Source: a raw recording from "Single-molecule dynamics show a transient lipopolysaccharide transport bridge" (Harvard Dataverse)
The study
The authors film single dye-labelled subunits (LptA to LptE) of the machine that carries LPS from the inner to the outer membrane of bacteria, inferred to be live Escherichia coli, to examine how the subunits behave.

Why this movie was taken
It is one of several recordings of labelled LptB, the cytoplasmic ATPase of the inner-membrane complex, in cells carrying an arabinose-inducible LptC-LptA fusion. Here the fusion was induced (arabinose concentration unknown); uninduced recordings are the control. The labelled subunit is inferred from strain numbers; tag and dye are unknown. Yellow to white is LptB by TIRF, which lights only the cell side next to the coverslip. Blue is one inverted phase-contrast still of cell bodies, taken about 15 s earlier and repeated in every frame, so it cannot show change and may be slightly offset. 150 frames, 0.10 s apart, 0 to 15.2 s, the start of a 41 s recording; no stimulus during it. The 30.7 µm crop was chosen for many spots (0.080 µm per pixel), smoothed, background-subtracted and shown at fixed contrast, without bleach or drift correction. Spots can vanish by bleaching, blinking or leaving the lit zone; some may be dye on the glass.

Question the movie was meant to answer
How do individual LptB spots move or stay in place when the LptC-LptA fusion is induced, compared with uninduced cells?

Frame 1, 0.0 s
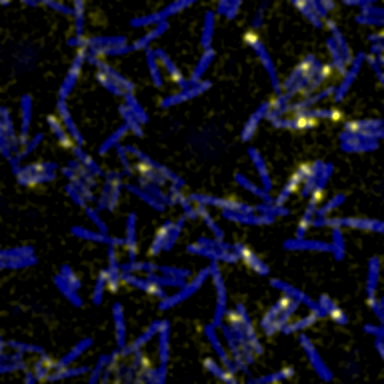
These rod-shaped bacteria, probably *E. coli*, must move LPS from the inner membrane, where it is made, to the outer membrane. From other work, a pair of LptB ATPases sits on the cytoplasmic face of LptF and LptG and burns ATP to extract LPS. The lipid then passes through LptC and a periplasmic bridge of LptA to LptD-LptE in the outer membrane. An unbridged inner-membrane complex should diffuse laterally, whereas one bridged to the outer membrane, whose proteins barely move, should be held nearly still. LptB motion therefore offers a readout of bridging, though not of ATP hydrolysis or LPS flow. Inducing the LptC-LptA fusion asks whether covalently joining these two parts changes that motion; it might favour bridges or disturb them.

At the start, the cells carry few distinct LptB spots, and many show none in the lit zone. Compact spots lie along cell bodies and at some ends, with two side by side in one rod; the brightest may hold several labelled molecules. Fainter signal fills other cells, possibly from fast-moving LptB blurred during exposure, out-of-focus label or autofluorescence. Compactness hints at slow motion, but one frame cannot distinguish tethered complexes from mobile ones, or from dye stuck to the glass.

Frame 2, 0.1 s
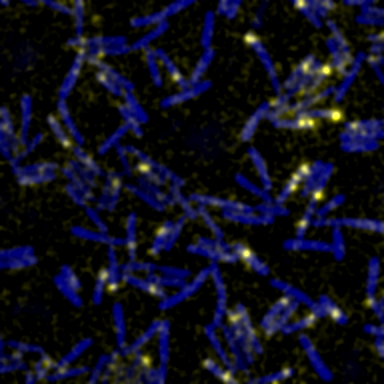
Most of the brighter LptB molecules hold their place along the cell bodies over this tenth of a second, as slow or tethered complexes would. The side-by-side pair in one rod, the spot at the neighbouring rod's end and the string in another cell all reappear at nearly the same positions. From other work, a freely diffusing inner-membrane complex of this size would typically move about 0.1 to 0.3 µm in that time, but one short step can be small by chance, so this fits bridging without showing it.

Brightness changes more than position. One member of the pair dims to match its partner, the end spot brightens, and spots in a small cell cluster at the far side fade into diffuse signal. Dye blinking, bleaching of one label among several, or LptB moving out of the lit zone could each do this; none implies a change in ATPase activity.

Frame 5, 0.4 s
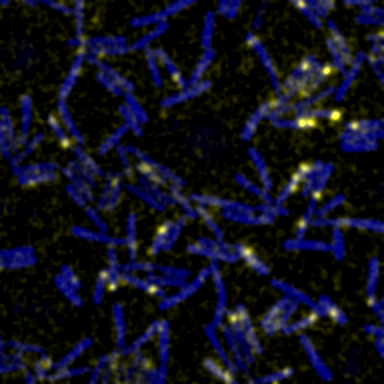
The longest-held LptB molecules now stay in place across four successive frames, which strengthens the case for slow or tethered complexes. The side-by-side pair keeps its spacing of roughly 0.65 µm; the gap between them fills briefly at 0.3 s and then reopens. The neighbouring end spot and the string of spots in another rod also stay put. By the step size given earlier, free diffusion would typically spread these molecules about 0.2 to 0.5 µm in 0.3 s. Bridging would explain such confinement, but so would dye on the glass, or complexes held at a pole or in a cluster.

Other LptB signal is less steady. In one clustered cell, a compact spot gives way to a fainter streak along the cell, perhaps a molecule moving during exposure. At one isolated rod's pole, the bright signal falls to about half, and what remains sits about 0.3 µm farther from the tip. The outermost label may have gone dark and left a weaker site behind it, or a molecule may have moved inward. A spot in a small cell fades at 0.2 s and is brighter than before by 0.4 s, as blinking or re-entry into the lit zone would produce.

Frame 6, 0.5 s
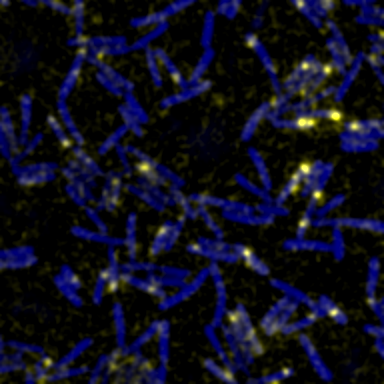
The persistent LptB molecules remain confined for another tenth of a second. The side-by-side pair, the neighbouring end spot and the two spots at the end of the clustered cells return to nearly the same places, so tethering or slow motion still fits, with dye on the glass not excluded.

In the rod with a string of spots, the spot nearest the end brightens while the middle one dims. A molecule hopping between them would have to cover about 1 µm, well beyond the expected step for a membrane complex in 0.1 s. Independent blinking, or a change in how many labels are lit at each site, is therefore likelier than exchange.

Elsewhere, LptB spots in a short cell and along a thin rod weaken to diffuse signal without a clear track leading away. Bleaching, blinking or faster, blurred motion could explain this; one frame cannot show whether the loss is permanent.

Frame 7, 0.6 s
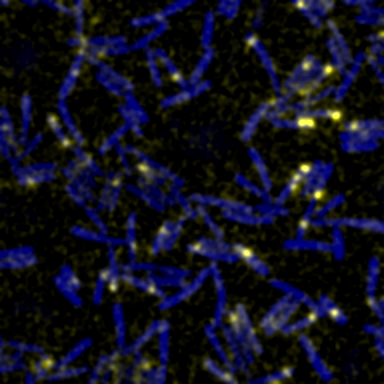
The brightest LptB molecules stay confined, now over six tenths of a second, while their signal keeps changing in place. In the side-by-side pair, the weaker member recovers to match its partner and the gap between them fills, as it did at 0.3 s, yet the pair's outer edges barely shift. Fluctuating label at two fixed sites, or small jitter of tethered complexes, explains this better than free diffusion. The partial recovery suits blinking more than permanent bleaching. In the string, the middle spot brightens again while the end one holds, which supports independent fluctuation over exchange.

Other LptB sites change in opposite directions. One end of a thin rod and a short cell across the field gain compact signal, whereas a spot in the clustered cells and one in the cell beside the pair dim. No track links gains to losses, so blinking or movement through the lit zone is likelier than transfer between cells.

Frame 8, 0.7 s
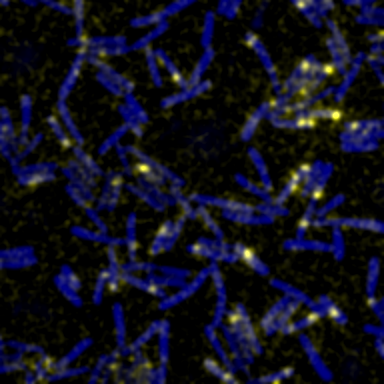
The bright LptB molecules remain confined while the number of photons from each site keeps changing. The side-by-side pair dims in both members and its gap reopens, with the spacing still about 0.7 µm. The gap closed at 0.6 s, when both members were brightest, so it probably filled through overlap of two clipped, bright spots rather than through LptB crossing between them. The neighbouring end spot stays bright and in place, and so do the two at the end of the clustered cells. Tethering or slow motion still fits, as does dye on the glass.

In the string, the LptB site nearest the end fades while the two behind it persist, again without a track between them. One pole of a distant short rod also loses most of its compact signal, while the site farther along that rod stays. Blinking, bleaching or departure from the lit zone could explain these losses. Faint LptB signal in the rod carrying the bright end spot now extends farther along its length, possibly mobile molecules blurred during exposure, but this is close to the frame-to-frame flicker.

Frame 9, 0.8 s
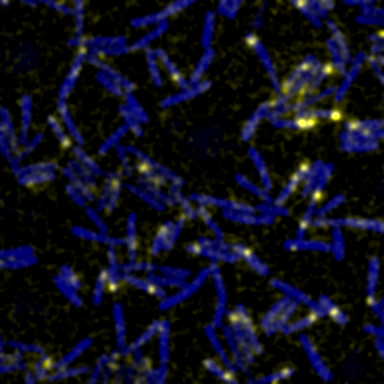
The bright LptB sites keep their positions for another tenth of a second, while signal among the clustered cells becomes more streak-like. The side-by-side pair regains brightness in both members at the same spacing, so the dimming at 0.7 s was not permanent bleaching of all its labels. The neighbouring end spot also stays put. The faint signal along that spot's rod has shrunk back, which weakens the suggestion of mobile LptB there.

Two other fades prove reversible, as blinking would be. In the string, the site nearest the end is compact again as the two behind it dim. Near the isolated rod's pole, LptB signal that had been weak since 0.4 s is bright again, so that label was not simply bleached.

In the clustered cells, faint LptB signal gathers into a streak more than 1 µm long that runs to one cell's end, and a compact spot near another cell's end smears. LptB diffusing during the exposure could produce this, perhaps as unbridged complexes beside confined ones, but one frame gives no track. Bright sites in two other cells fade in place, which suits blinking, partial bleaching or departure from the lit zone.

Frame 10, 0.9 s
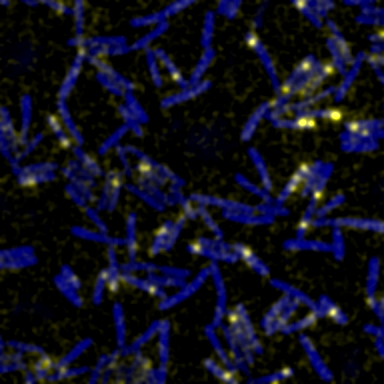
Among the clustered cells, LptB signal that was a streak at 0.8 s is now a compact spot near the streak's cell-end side, and diffuse signal at another cell's end has thinned. A molecule that moved during one exposure and then slowed, perhaps by joining a bridge or reaching the pole, could look like this. So could two labels blinking at separate sites, and a change between two frames is not a track. The cluster's other two spots stay in place, one of them sharpening.

The side-by-side pair remains confined at its usual spacing, with a clearer gap. The neighbouring end spot holds its place but broadens slightly along its rod, too little to separate small motion from clipped brightness. In the string, the LptB site farthest from the end becomes compact again while the end site persists, another reversible fluctuation. Bright sites in two distant cells weaken, with no path showing where the label went.

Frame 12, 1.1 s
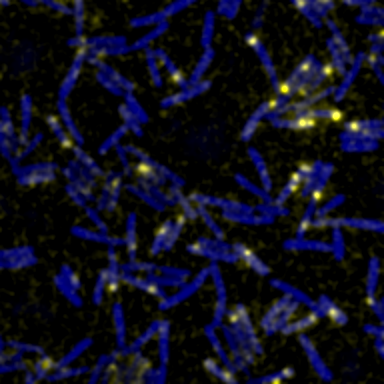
Among the clustered cells, the LptB spot that became compact at 0.9 s now stays at that cell end for three frames and brightens sharply at 1.1 s. Staying put supports confinement there, by bridging or at the pole, but the earlier streak remains too little to show that a moving molecule arrived. The brightening probably means more lit labels, through blinking or another LptB entering the site, rather than tighter tethering. Diffuse signal within the cluster rises at 1.0 s and thins by 1.1 s, with no track joining it to this spot. A second spot brightens at the near end of an adjoining rod, about 1.6 µm away, where weaker LptB signal has flickered since the start.

The side-by-side LptB pair keeps its spacing while one member dims, and the neighbouring end spot stays fixed. In the string, the site nearest the end broadens and weakens as the middle one sharpens, again consistent with independent fluctuation rather than exchange.

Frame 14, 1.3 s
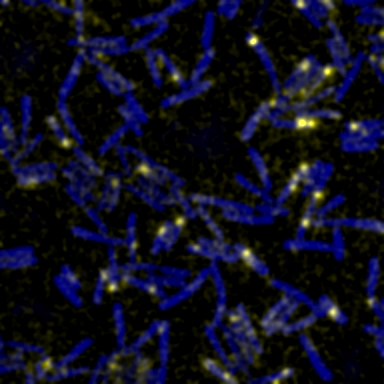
The LptB site at the neighbouring rod's end, fixed since the start, loses most of its signal over two frames, dimming in place at 1.2 s and leaving only a faint patch at 1.3 s. Stepwise bleaching of several labels, or one label going dark partway through an exposure, would look like this; so could LptB leaving too fast to form a spot, though no track leads away.

The bright spot at the clustered cell's end disappears more abruptly, between 1.1 and 1.2 s, and stays absent at 1.3 s. Such an all-at-once loss fits one label or one departing complex better than several labels bleaching independently, so it weakens my earlier suggestion that extra labels caused its brightening. Neither loss shows a bridge breaking.

The side-by-side pair stays about 0.7 µm apart and brightens, so its confinement now spans 1.3 s. In the string, the middle site weakens while the end site sharpens, again without visible exchange.

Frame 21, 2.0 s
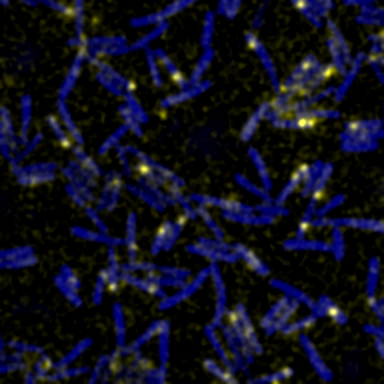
Some LptB sites now go dark and stay dark, while others remain confined or come back. In the string, the site farthest from the cell end disappears at 1.5 s and has not returned by 2.0 s, unlike the earlier quick flickers. The end spot beside the pair, lost by 1.3 s, has not recovered either, apart from faint signal. Bleaching, departure or a long dark state fit these losses better than brief blinking. By contrast, the clustered-cell-end spot that vanished at 1.2 s is lit again, more weakly, from 1.6 s, which favours blinking or re-entry there.

The bright LptB site near the isolated rod's pole holds to 1.6 s, then fades over about 0.3 s to a dimmer spot about 0.2 µm farther from the pole. A second, weaker complex nearby or a small step could explain that. In a short mid-field rod, a spot held since the start weakens from 1.9 s into elongated, diffuse signal, as a released complex or lost label over mobile LptB would look.

At another clustered cell's end, LptB alternates between a compact spot and a short streak without travelling away, suggesting local jitter or unresolved sites. The side-by-side pair has now stayed confined for 2 s, although dye on the glass remains possible.

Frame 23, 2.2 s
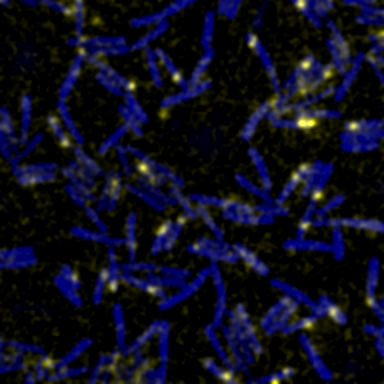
Confined LptB still dominates, but label at individual sites is lost or regained without visible travel. In a group of parallel rods far from the clustered cells, a bright spot holds its place through 2.1 s and is gone at 2.2 s. That one-frame loss suits a single label bleaching or blinking, or a complex leaving the lit zone. A spot in a short rod dims and stretches at 2.2 s while one sharpens in an adjoining rod. They lie about 2 µm apart in what appear to be separate cells, so independent events are likelier than transfer.

At the clustered cell's end, the LptB streak shrinks into a dimmer compact spot by 2.1 s and stays there, favouring local jitter or unresolved sites over escape. Near the isolated rod's pole, signal extends back poleward by about 0.2 µm, which weakens the idea of a lasting step.

The side-by-side pair keeps its place; its gap fills as the weaker member brightens, again probably overlap.

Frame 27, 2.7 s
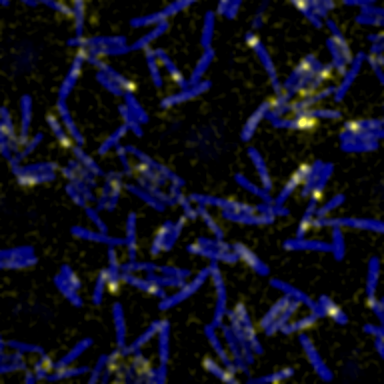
The persistent LptB sites remain confined, now for 2.7 s. Scaling from the earlier step size, a freely diffusing complex would typically have spread about 0.5 to 1.5 µm by now. Instead, the side-by-side pair stays resolved at its usual spacing, even as one member dims from 2.4 s. Tethering still fits, with dye on the glass unexcluded.

The site near the isolated rod's pole, dim since 1.8 s, returns to nearly full brightness by 2.7 s, and its centre moves back poleward to where it was at 1.6 s. That reversal suits a label blinking beside a weaker, more interior site better than bleaching or a lasting step.

In the curved rod leading out of the cluster, a compact LptB spot appears near the free end only at 2.3 s and is gone at 2.4 s. A mobile complex pausing briefly or a blinking label could do this; no track separates them. By contrast, LptB at the clustered cell's end brightens in place through 2.6 s and then weakens, with only slight drift, again favouring local confinement.

In the string, the end site sharpens and weakens while the middle one persists, without visible exchange. Spots in a mid-field group of rods and a nearby short cell fade in place over several frames, suiting loss or blinking of some labels more than escape.

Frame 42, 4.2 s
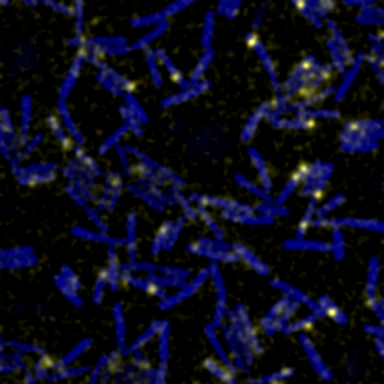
The side-by-side LptB pair loses one member: both sites stay bright and about 0.7 µm apart through 3.9 s, but by 4.2 s only the one nearer the rod's end remains, still in its old position. The survivor confirms two separate sites and now counts as more than 4 s of confinement, consistent with tethering. Its lost partner left no visible track, so bleaching, long-lived blinking or departure all fit; the loss is not evidence that a bridge broke.

The cell-end site in the cluster that flared at 1.1 s flares again at the same place at 2.8 s and is dark by 3.1 s. Repeated lighting of one spot on the cell suits a held, blinking label, or a site that LptB leaves and re-enters.

In the string, the two remaining LptB sites, briefly merged into a streak at 2.7 s, resolve again about 0.9 µm apart, so the streak looks like fluctuating label rather than lasting movement. In a distant cell group, another LptB site dims in place and is gone by 3.8 s.

A spot just beyond one rod's end, lit at 2.0 to 2.2 s, flashes again at 2.9 s and faintly at 3.7 to 3.9 s. It is probably dye on the glass; if so, blinking at a fixed position need not come from bridged LptB.

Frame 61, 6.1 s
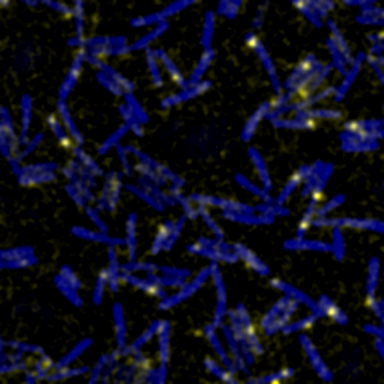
Most of the long-lived LptB sites stay confined, and the losses still occur in place. The surviving member of the side-by-side pair dims briefly near 4.8 s, then brightens without leaving its position, so its confinement now exceeds 6 s. In the string, the end site is gone by 4.3 s, within a single frame, and has not returned by 6.1 s, while the middle one holds. Bleaching, a long dark state or departure from the lit zone could each explain that.

LptB at the isolated rod's pole again shows that a fade need not be final: it dims from 4.8 s, almost vanishes at 5.1 s and is bright again at the same place by 5.7 s. While it is dim, the faint remnant lies about 0.2 µm farther from the pole, as it did near 2 s, so a weaker second site there is likelier than a step. Reversible blinking or brief exit and return fits the main site better than bleaching.

Among parallel rods farther away, a compact spot is bright by 5.9 s and stays put at 6.1 s. A mobile LptB may have been captured there, but no approach is visible, so a label emerging from a dark state is equally plausible.

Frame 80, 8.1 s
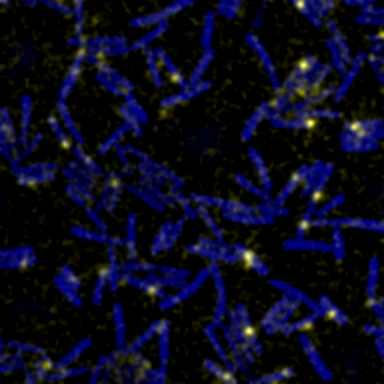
Confined LptB still dominates, but the confined sites now differ in how tightly they are held. The surviving member of the side-by-side pair stays within roughly 0.1 µm from 6.1 to 8.1 s, as a bridged complex or dye on the glass would. At a nearby cluster cell's end, another site wanders poleward by about 0.3 µm from 6.2 s, then shifts back between 7.5 and 7.8 s and settles about 0.15 µm from where it began. Looser local confinement, or labels alternating between unresolved sites, could do this.

The LptB site at the isolated rod's pole, which recovered earlier, is still bright at 6.4 s, gone by 6.7 s and absent through 8.1 s. Bleaching, another dark period or departure could explain this; no track leads along the rod.

In the short mid-field rod that lost its spot near 2 s, faint LptB signal becomes compact again by 6.4 s within about 0.1 µm of the old site, then ranges over some 0.4 µm to 8.1 s. Return to the same place favours a label relighting at a held site over chance capture of a mobile complex. In the blocky cell group, a second spot lights about 0.7 µm from the steady one at 7.8 to 8.2 s.

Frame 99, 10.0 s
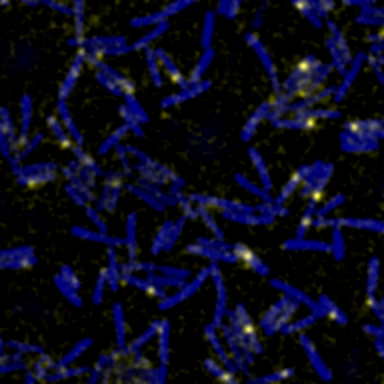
Most bright LptB sites stay confined, but one compact spot slides. On a thin rod, it holds position to 8.6 s, moves about 0.35 µm along the cell in small successive shifts between 8.7 and 9.1 s, and is still near there at 10.0 s. The bright site at that rod's other end does not follow, so drift of the sample cannot account for it. Passing through intermediate positions fits a loosely held or slowly diffusing complex better than dye fixed to the glass, although one label fading as a near neighbour brightens could mimic it.

In a short rod across the field, a bright LptB site loses about half its signal by 8.3 s, and the remnant sits roughly 0.25 µm away, toward the cell's side, before brightening again from 9.6 s. One label going dark beside another explains this without movement.

Other sites change only in brightness. In a short mid-field rod, LptB fades to diffuse signal at 9.0 s, is compact at 9.4 s, fades again at 9.7 s and is back at 10.0 s, within about 0.3 µm. Repeated return to one place suits blinking of held label, or brief exit from the lit zone, more than escape and recapture.

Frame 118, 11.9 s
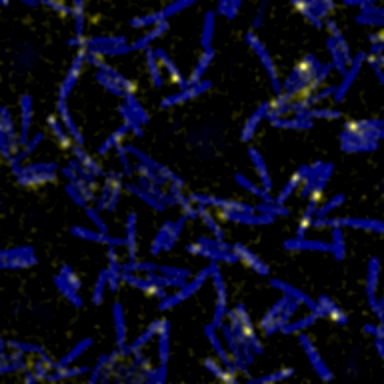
Confined LptB still dominates, and the interval brings more losses in place than movements. The site that slid along its thin rod goes back: by 11.0 to 11.2 s it lies within about 0.1 µm of where it was before 8.7 s, then shifts partway out again. Such to-and-fro motion suits local confinement, or alternation between close sites, rather than escape. The two other bright sites on neighbouring rods keep their positions to within about 0.2 µm.

The surviving member of the side-by-side pair stays bright and fixed through 11.4 s, then is gone by 11.6 s and still absent at 11.9 s. It had been held for more than 11 s, far longer than free diffusion would allow, though dye on the glass could do the same. In a short mid-field rod, a bright site is lost between 10.7 and 11.0 s, leaving diffuse signal. Bleaching, a long dark state or quick departure fits both losses; neither shows a bridge opening.

Other spots light up without a visible approach. In the blocky cell group, the second LptB spot, lit before at 8 s, is back from about 10.3 to 11.3 s, then weakens. Two more, about 1.4 µm apart beside mid-field rods, appear at 10.7 and 11.2 s, and only one clearly remains at 11.9 s. Capture of mobile LptB is possible, but since they lie at cell edges, blinking dye on the glass could explain these two as well.

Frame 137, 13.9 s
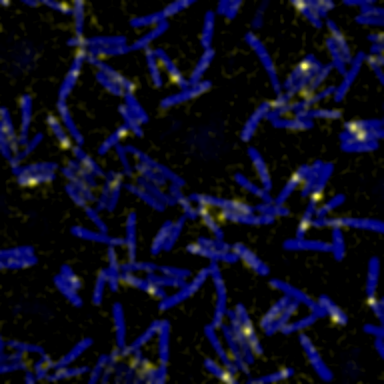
Confined LptB still dominates, and this interval mainly shows label returning to sites already used. In the blocky cell group, the second LptB spot, weak at 11.9 s, is back by 12.2 s and bright at 13.6 to 13.9 s, at a similar distance from its steady neighbour. Beside the mid-field rods, one of the two edge spots, nearly gone at 11.9 s, is present at 12.2 to 12.5 s, faint or absent at 12.9 to 13.3 s and lit again by 13.6 s. At a distant rod's end, a spot dark since about 10 s relights by 13.5 s within about 0.1 µm of its old place. Repeated reappearance at the same place suits blinking of held label, bridged or stuck to the glass, more than repeated capture of mobile LptB.

The three bright sites on neighbouring rods hold position to within about 0.2 µm while fluctuating in brightness. In a short rod across the field, a place that has carried faint LptB signal throughout becomes a bright compact spot by 13.9 s. It shows no approach, so capture and label turning on remain equally possible.

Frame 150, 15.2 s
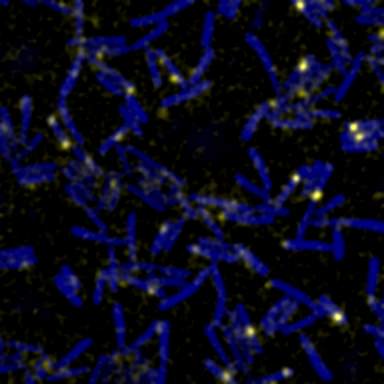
LptB still divides mainly into sites that hold position and sites that go dark in place, with two bright spots creeping. Of the three bright sites on neighbouring rods, the one that had slid to and fro stays lit through 14.5 s and is absent from 14.8 to 15.2 s, while the other two remain within about 0.2 µm. In the blocky group, the pair persists about 0.9 µm apart: the steady member has not moved, but the second, brightening, has shifted about 0.2 µm away from it since 13.6 s. In the short rod that lost half its signal at 8.3 s, a bright LptB spot also moves about 0.2 µm without dimming. Loosely held complexes or unresolved neighbours lighting in turn could explain both.

The compact LptB site in another short rod is lost by 14.5 s, and the distant rod-end spot by 14.8 s, so neither recent appearance was lasting. No track leads away from any loss, leaving bleaching, a dark state or departure possible.

A faint patch about 0.6 µm beyond a rod's end, where spots flashed at 2 to 4 s, relights by 14.4 s and is still visible at 15.2 s. Probably dye on or near the glass, it again shows that immobility alone cannot identify a bridge. Many LptB sites stay confined after fusion induction, but only the uninduced recordings can show whether the fusion changed that.

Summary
LptB is the ATPase that powers LPS extraction from the inner membrane. In other work, a protein bridge through LptC and LptA links its complex to LptD-LptE in the outer membrane [PMC9972910]. Inner-membrane proteins generally diffuse through the cell but slow when coupled to outer-membrane ones [PMC5852019], so bridged LptB should stay nearly still. Here most compact LptB sites held position. A side-by-side pair stayed about 0.7 µm apart to 3.9 s; one member was gone by 4.2 s, and the survivor stayed within about 0.1 µm until it went dark at 11.5 s. Other sites, including the steadier one in the blocky group and one beside the string rod, are lit in place at 0.0, 2.0, 6.1 and 15.2 s.

Most changes were in brightness, and many reversed. LptB at an isolated rod's pole faded near 2 s and 5.1 s, returned both times, and was gone by 6.7 s. Movement was rarer: one site slid about 0.35 µm along a thin rod between 8.7 and 9.1 s and was back by 11.2 s, and a cluster site wandered about 0.3 µm between 6.2 and 7.8 s. Losses left no visible tracks, so none shows a bridge breaking.

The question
The movie answers partly. With the fusion induced, the visible LptB spots mostly stay in place for seconds, as 0.0 to 3.9 s shows for the pair and 0.0 to 15.2 s for the longest-held sites. Spots that could be followed spread at only about 0.002 µm² per second. A minority shift or wander locally (6.2 to 11.2 s), and no clear long-range track was seen. This fits bridging, but polar trapping, clustering or dye on the glass could also hold spots still; a patch beyond a rod's end, lit on and off from 2.0 to 15.2 s, illustrates the last. Fast LptB may be blurred into the diffuse signal and missed.

For comparison, two uninduced recordings followed the same way also contain many held spots. Their apparent spreading, about 0.005 and 0.009 µm² per second, overlaps that of four induced recordings including this one (0.002 to 0.007). Confinement is therefore not unique to induction, and any change due to the fusion is not resolved here.

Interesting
First, confinement varies. LptB in one short rod stays within about 0.2 µm from 0.7 to 7.6 s, loses half its signal by 8.3 s with the remnant about 0.25 µm away, and lies roughly 0.5 µm from the old site at 15.2 s after creeping about 0.3 µm from 13.3 s. Separate molecules lighting in turn explain the first change; the creep could be weaker tethering or slow movement of the outer-membrane partner. Confidence is low. Tracking two-colour LptB and LptD would test whether they move together.

Second, some sites dim partially or relight in place: the pole site, a cluster cell end (1.1 and 2.8 s), a mid-field rod dark from about 2 to 6.3 s, and the blocky group's second site (8, 11 and 12 to 15 s). They may hold several LptB copies, or clustered complexes. I am fairly sure of the fluctuation, unsure of its cause. Counting bleaching steps, with sparse labelling and dye-only controls, would help.

Third, several sites lie near cell ends, perhaps because complexes are retained at the poles. Confidence is low: the crop is selected and the cell image may be offset. Mapping sites along many simultaneously imaged cells, against an unbridged inner-membrane protein, would test it.

